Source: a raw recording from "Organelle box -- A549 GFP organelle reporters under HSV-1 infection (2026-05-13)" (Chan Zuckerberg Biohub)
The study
Live A549 human lung adenocarcinoma cells, each well carrying one of eight GFP-tagged organelle markers, were left uninfected or infected with mCherry-tagged herpes simplex virus 1 (HSV-1) at MOI 3 and imaged on a spinning-disk confocal. The collection allows each organelle to be compared with and without infection.

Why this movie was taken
It is one field of the uninfected control for the MAP4 marker (well D2, 8 fields; the infected well C2 has 16). Nobody chose it for what it shows. Four panels of one field: top left, GFP-MAP4 (microtubules), maximum projection that may not span the whole cell depth; top right, label-free phase, one plane; bottom left, the virus's mCherry channel, which reports infected cells, one plane; bottom right, Hoechst (DNA), one plane. There are 8 frames, at 0, 3, 6, 9, 12, 15, 18 and 21 h after virus was added to the infected wells; no virus was added here. Scale 0.352 µm per pixel. Cells can move, divide or detach unseen between frames. Fluorescence is shown with fixed contrast and gamma 0.7, so the brightest parts can saturate; bleaching, drift and focus are uncorrected. Fields of one well may overlap and are not independent replicates.

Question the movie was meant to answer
Without virus, what do the microtubule marker, cell shape, cell number and nuclei do over 21 h, as a baseline for the infected wells?

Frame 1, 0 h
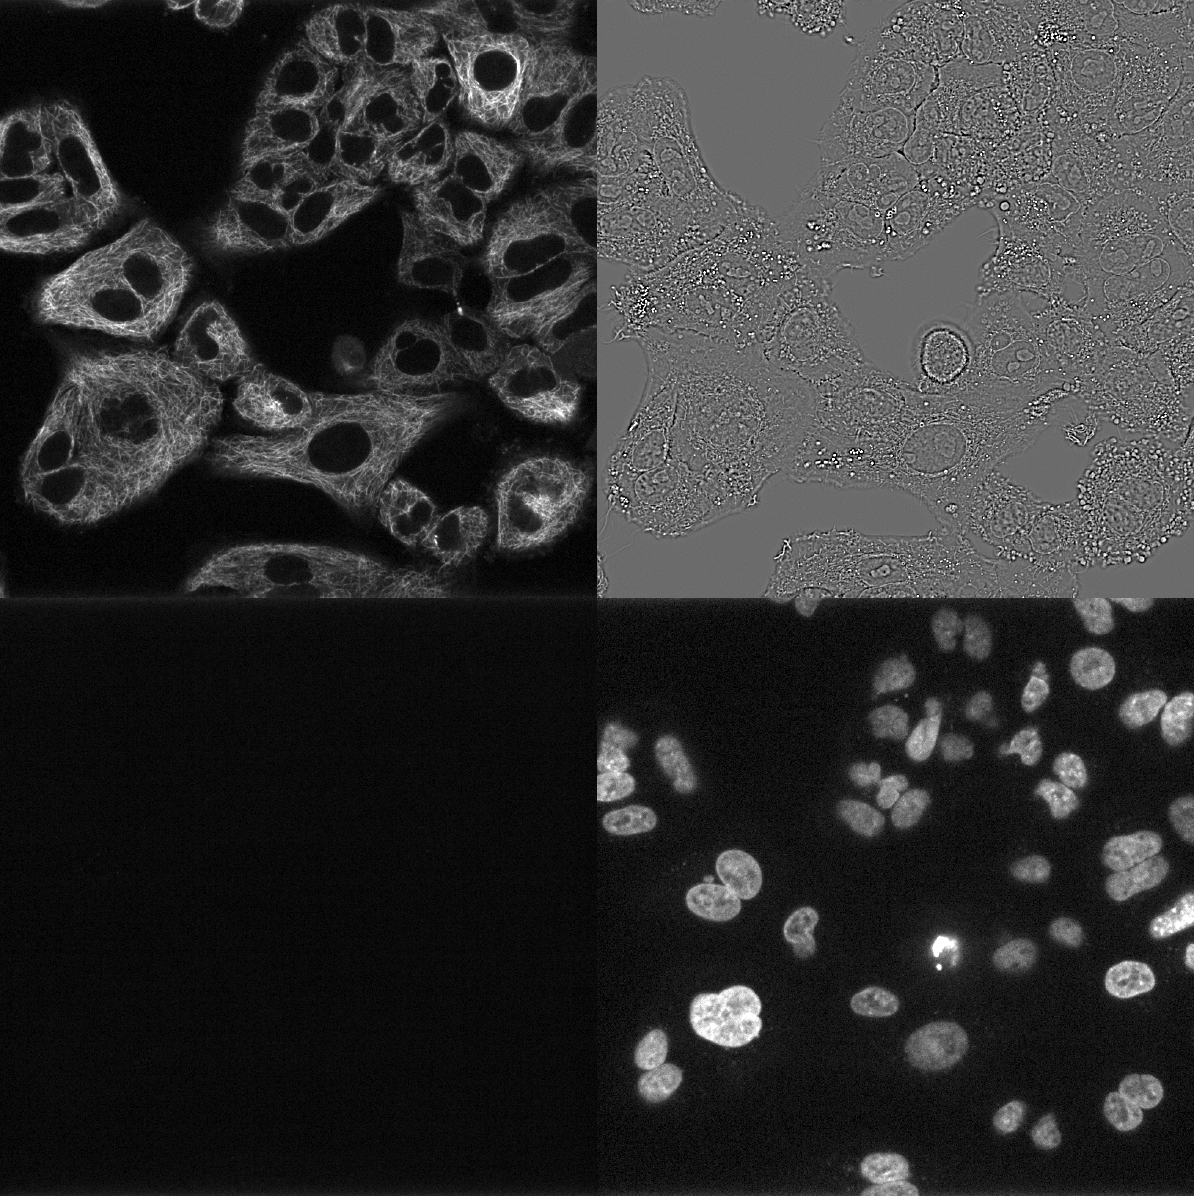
A549 cells are lung adenocarcinoma cells that grow as epithelial islands. GFP-MAP4 binds along their microtubules, the tracks on which motors carry organelles and from which cells build spindles at mitosis. HSV-1 is known to ride dynein along these tracks to the nucleus and, in many cell types, to reorganise them later. This uninfected well tests what the network, cell shape and nuclei do without virus, and the empty mCherry channel fits that.

The cells are mostly in interphase: they are spread flat in islands with open substrate between them, and MAP4 decorates dense filament meshworks that curve around dark nuclei and reach the cell edges. One flat cell at the right edge is an exception: its MAP4 signal is several times dimmer than its neighbours' and smooth, probably because it expresses little of the marker. No clear spindle is visible. Two small, intense MAP4 spots, each between neighbouring cells, may be midbodies left from recent divisions.

The population is already uneven without virus. Some cells appear to hold two nuclei, one very large cell has a big, lobed, Hoechst-rich nucleus, and a small DNA body beside one nuclear pair is probably a micronucleus. These suggest failed or faulty divisions and polyploidy. One cell at the edge of the central gap has rounded up, with very bright, compact DNA clumps and a separate fragment. Its smooth, bleb-free outline fits mitosis with chromosomes not gathered into a plate. Its MAP4 is dim with no spindle, but a tall cell's spindle could lie outside the imaged depth; early apoptosis remains possible.

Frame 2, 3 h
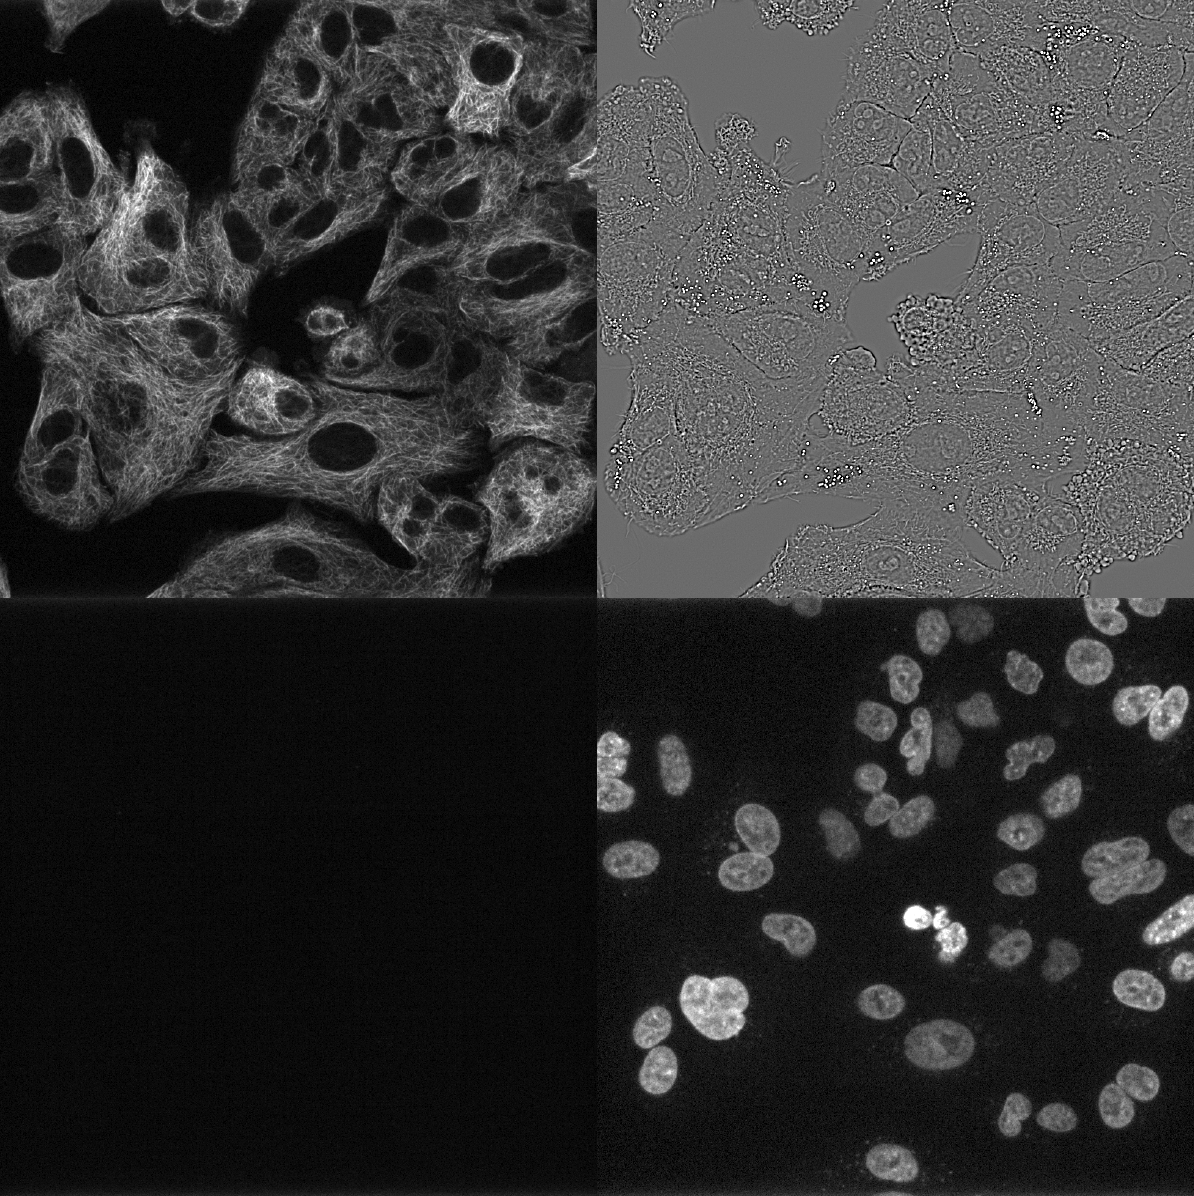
The uninfected cells are spreading and crawling into free substrate, so their cover of the field rises from about 54% to 72% by 3 h and the central gap shrinks. The binucleate cell with the probable micronucleus shows it best: both nuclei and the small DNA body moved about 16 µm together, and MAP4-decorated microtubules now run in near-parallel bundles into a new protrusion. Aligned microtubules probably support this polarity by guiding traffic forward, while actin likely drives the protrusion. The networks stay filamentous, except in the flat, MAP4-dim cell at the right edge, and mCherry stays empty.

The rounded cell at the gap has apparently become two small bodies under a heavily blebbing surface, with at least three compact DNA masses between them. MAP4 is already denser in both bodies than in the rounded cell, as expected if interphase microtubules are returning after mitosis. Unequal DNA masses then point to a faulty division, perhaps multipolar or with lagging chromosomes. Apoptosis, in which cells bleb and microtubules are known to reassemble late, is the main alternative.

Both possible midbody spots have gone, consistent with completed abscission, though the separation itself was not seen.

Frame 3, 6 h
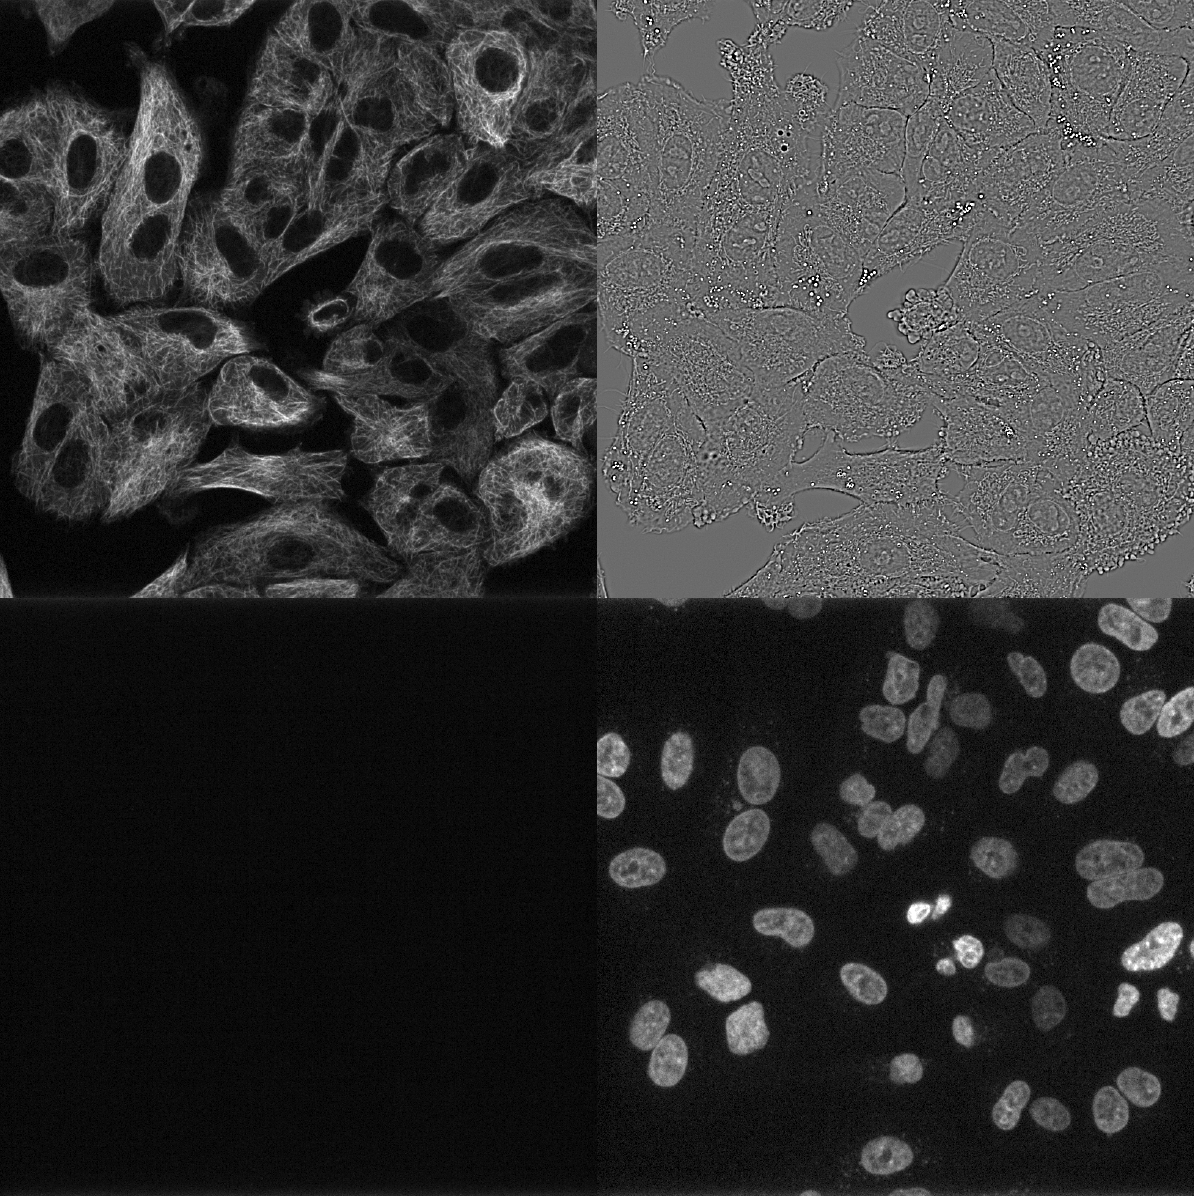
Uninfected cells are cycling: at least two cells probably completed mitosis unseen between frames. In the long cell below the central gap, a large oval nucleus has been replaced by two small, compact ones in separate MAP4-filled bodies, and bare substrate has opened beside them. Another pair of small, bright nuclei near the right edge lies in two small, neighbouring cells. Compact nuclei and small bodies fit early G1, with spindle tubulin already rebuilt into interphase arrays.

The very large lobed nucleus is now two Hoechst-rich, angular nuclei. The polyploid cell probably divided its chromosomes, but separated lobes could look similar, and cytokinesis is unclear.

Of the two bodies at the gap, one has flattened, with MAP4 filaments around a compact nucleus and a smaller DNA piece, while the other stays rounded and still blebs vigorously. This favours faulty mitosis with at least one surviving daughter, although a neighbour engulfing debris is possible.

The binucleate cell kept migrating, its two nuclei advancing another 13 and 19 µm. mCherry remains empty.

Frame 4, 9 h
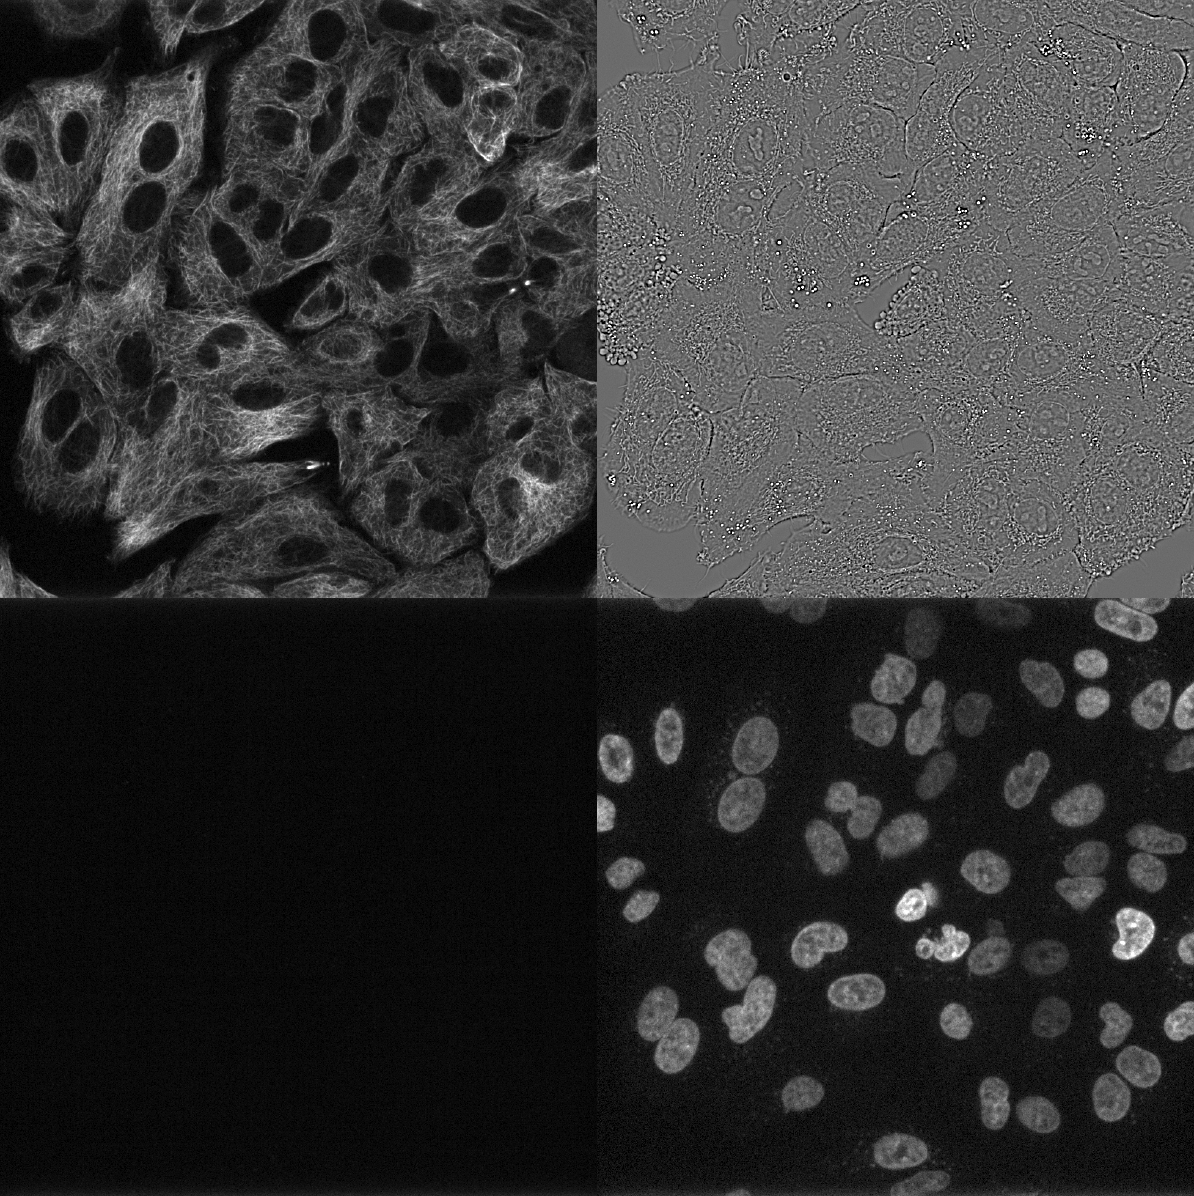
Uninfected cells keep dividing, and at least two more mitoses probably occurred unseen. Near the top right, one large round nucleus has become two small, round ones in small MAP4-bright bodies, and a small pair has replaced a single nucleus at the left edge. Where two large nuclei overlapped at the right, four smaller ones now surround two intense MAP4 spots about 6 µm apart. These resemble the two microtubule arms of a midbody in late cytokinesis, or two separate midbodies. A binucleate cell or two overlapping cells could have divided.

The daughters below the central gap have separated from about 24 to 60 µm, and one ends in a bright, tapering MAP4 tip that points at its sister, probably a midbody remnant, supporting the 6 h division. The two angular nuclei are less Hoechst-bright, as expected if they are decondensing after mitosis, though Hoechst is fading across the field.

The rounded body at the gap has lengthened and holds MAP4 filaments around its nucleus, although its surface still blebs. Both bodies have now kept intact nuclei and MAP4 filaments for hours, which fits faulty mitosis with two surviving, abnormal daughters better than apoptosis. Migration further narrows the central gap; mCherry remains empty.

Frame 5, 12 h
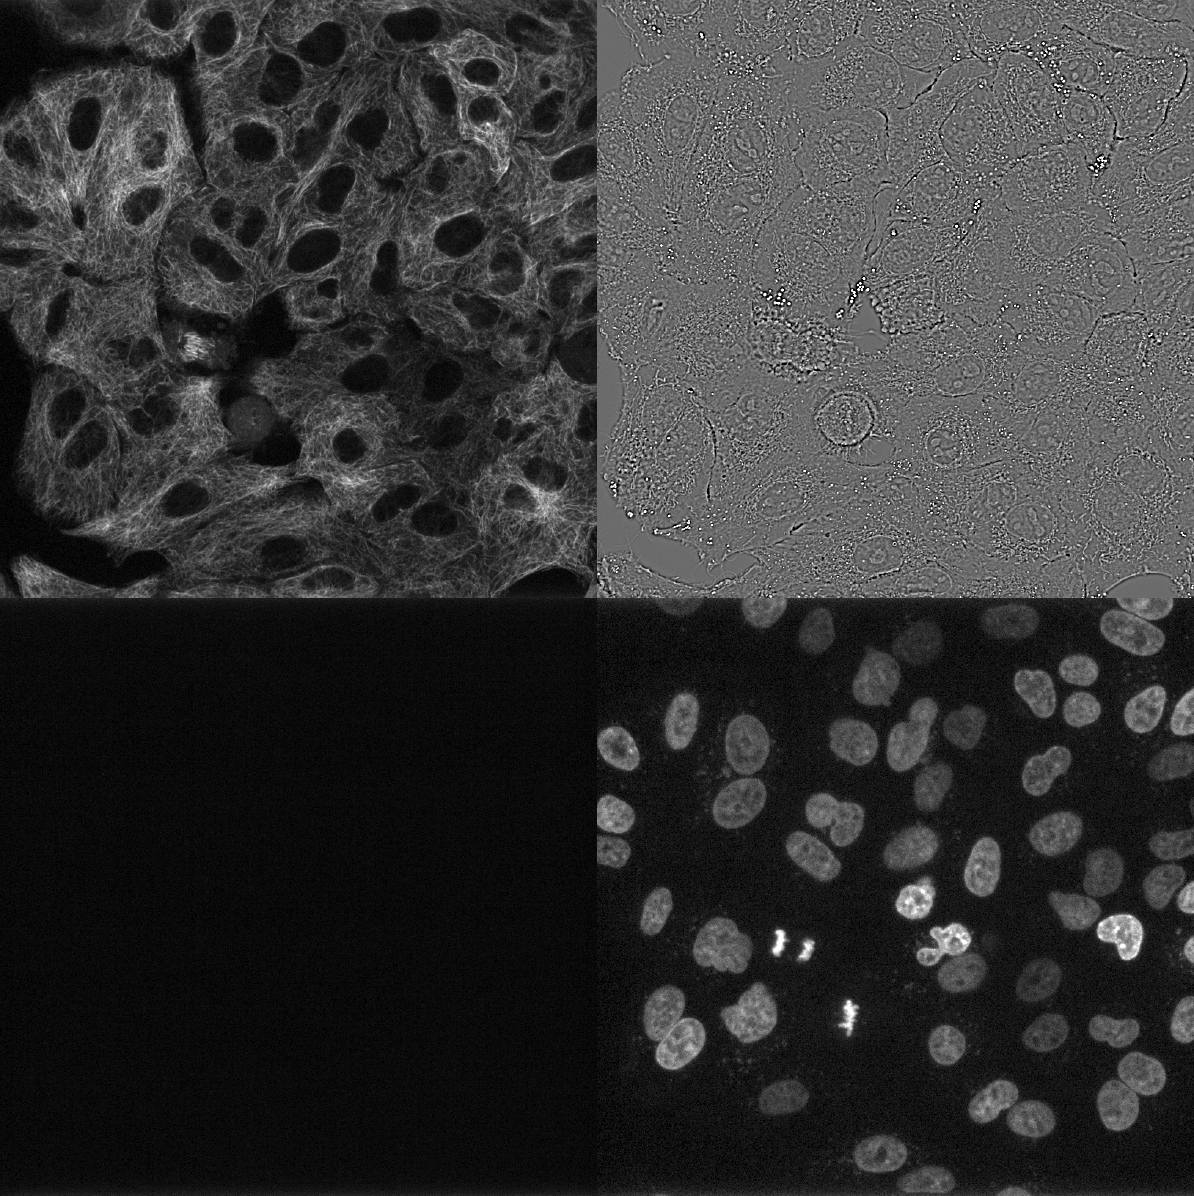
Mitosis is now caught directly: two interphase cells beside the central gap have dismantled their filament meshworks and are dividing. In one, two compact chromosome sets lie about 10 µm apart, with parallel MAP4-decorated bundles between them. This is anaphase, and the bundles are probably the central spindle, which helps separate the sets and position the cleavage furrow. Its neighbour has rounded up with its chromosomes in a narrow plate, most likely metaphase seen edge-on. Its MAP4 looks diffuse; the spindle may lie outside the imaged depth, so missing filaments do not mean missing microtubules. Retraction during rounding probably opened the bare patches beside both cells.

The paired midbody-like MAP4 spots and the bright daughter tip have gone, consistent with finished abscission. Both abnormal daughters persist with Hoechst-bright nuclei, supporting survival so far, though one is still blebbing, far longer than the minutes usual after mitosis.

The migrating binucleate cell has nearly stalled: its nuclei moved only about 2 µm and its long protrusion is gone, perhaps through crowding. mCherry remains empty.

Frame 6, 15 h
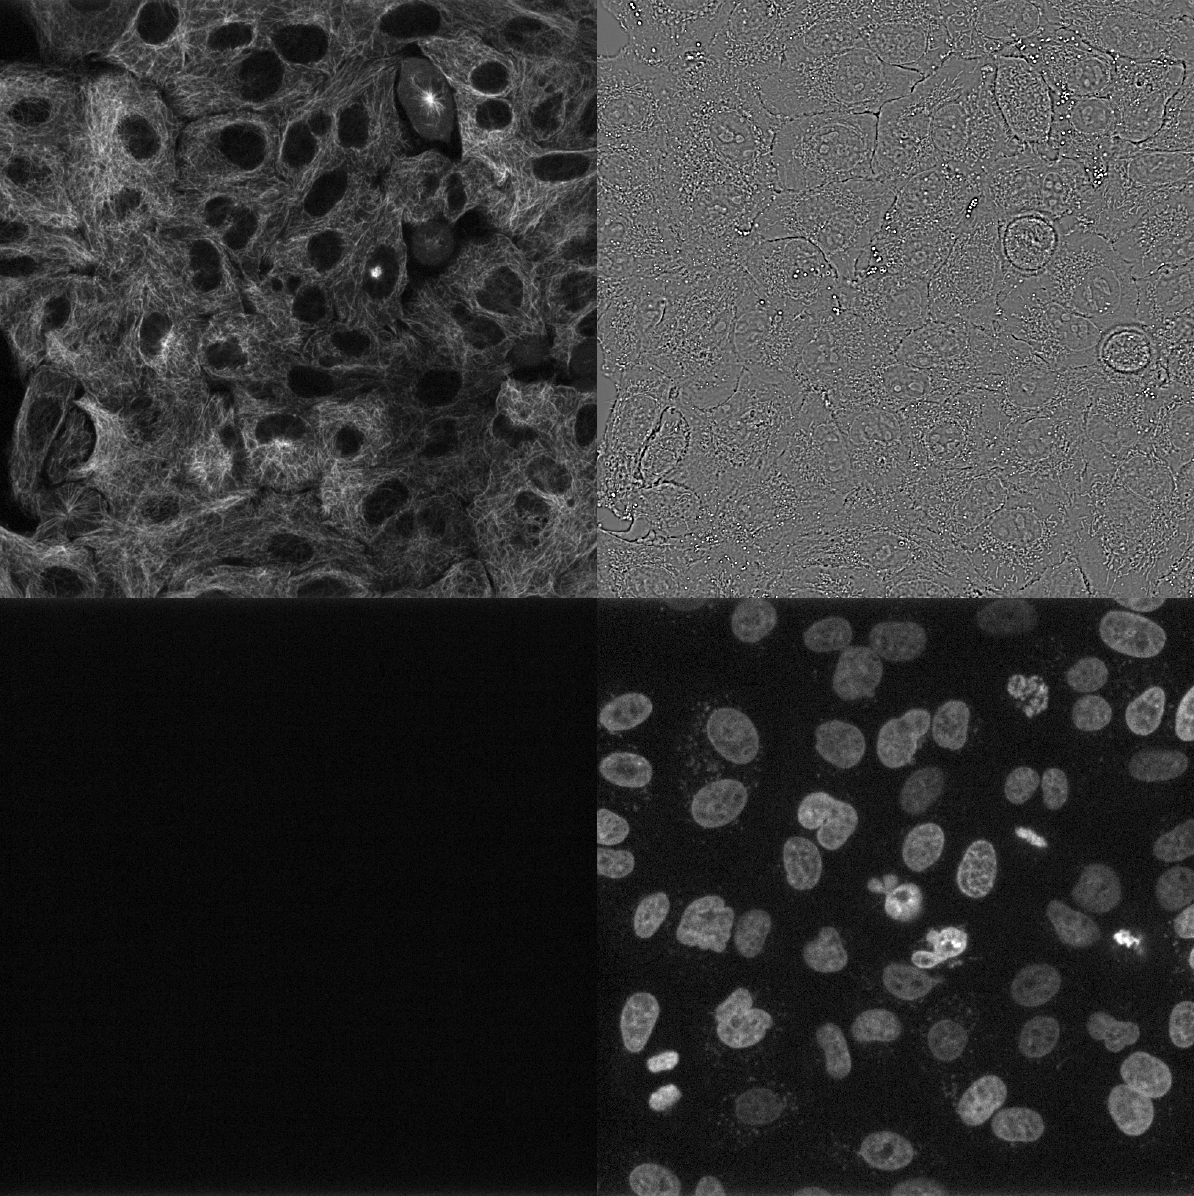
Uninfected cells are still proliferating, and both divisions caught at 12 h apparently finished. Two daughter nuclei now lie about 27 µm apart where anaphase was, and another pair, about 17 µm apart, replaces the metaphase plate. All four have decondensed, MAP4 meshworks have returned around them, and respreading cells have closed the central gap.

More cells are dividing, at different stages. One nucleus has coarse chromatin threads and an intense MAP4 focus, probably prophase with a maturing centrosome. In an elongated cell above it, condensed chromosomes surround one bright aster: early prometaphase, although a monopolar or end-on spindle could look similar. Two rounded cells hold condensed chromosomes, one a clear metaphase plate, and again show only diffuse MAP4. At the lower left, two compact sets about 12 µm apart in adjoining bodies fit late anaphase or telophase.

The abnormal daughters persist with bright, lobed nuclei, one beside small DNA bodies that are probably micronuclei. mCherry remains empty, so rounding and local loss of MAP4 filaments belong to the uninfected baseline.

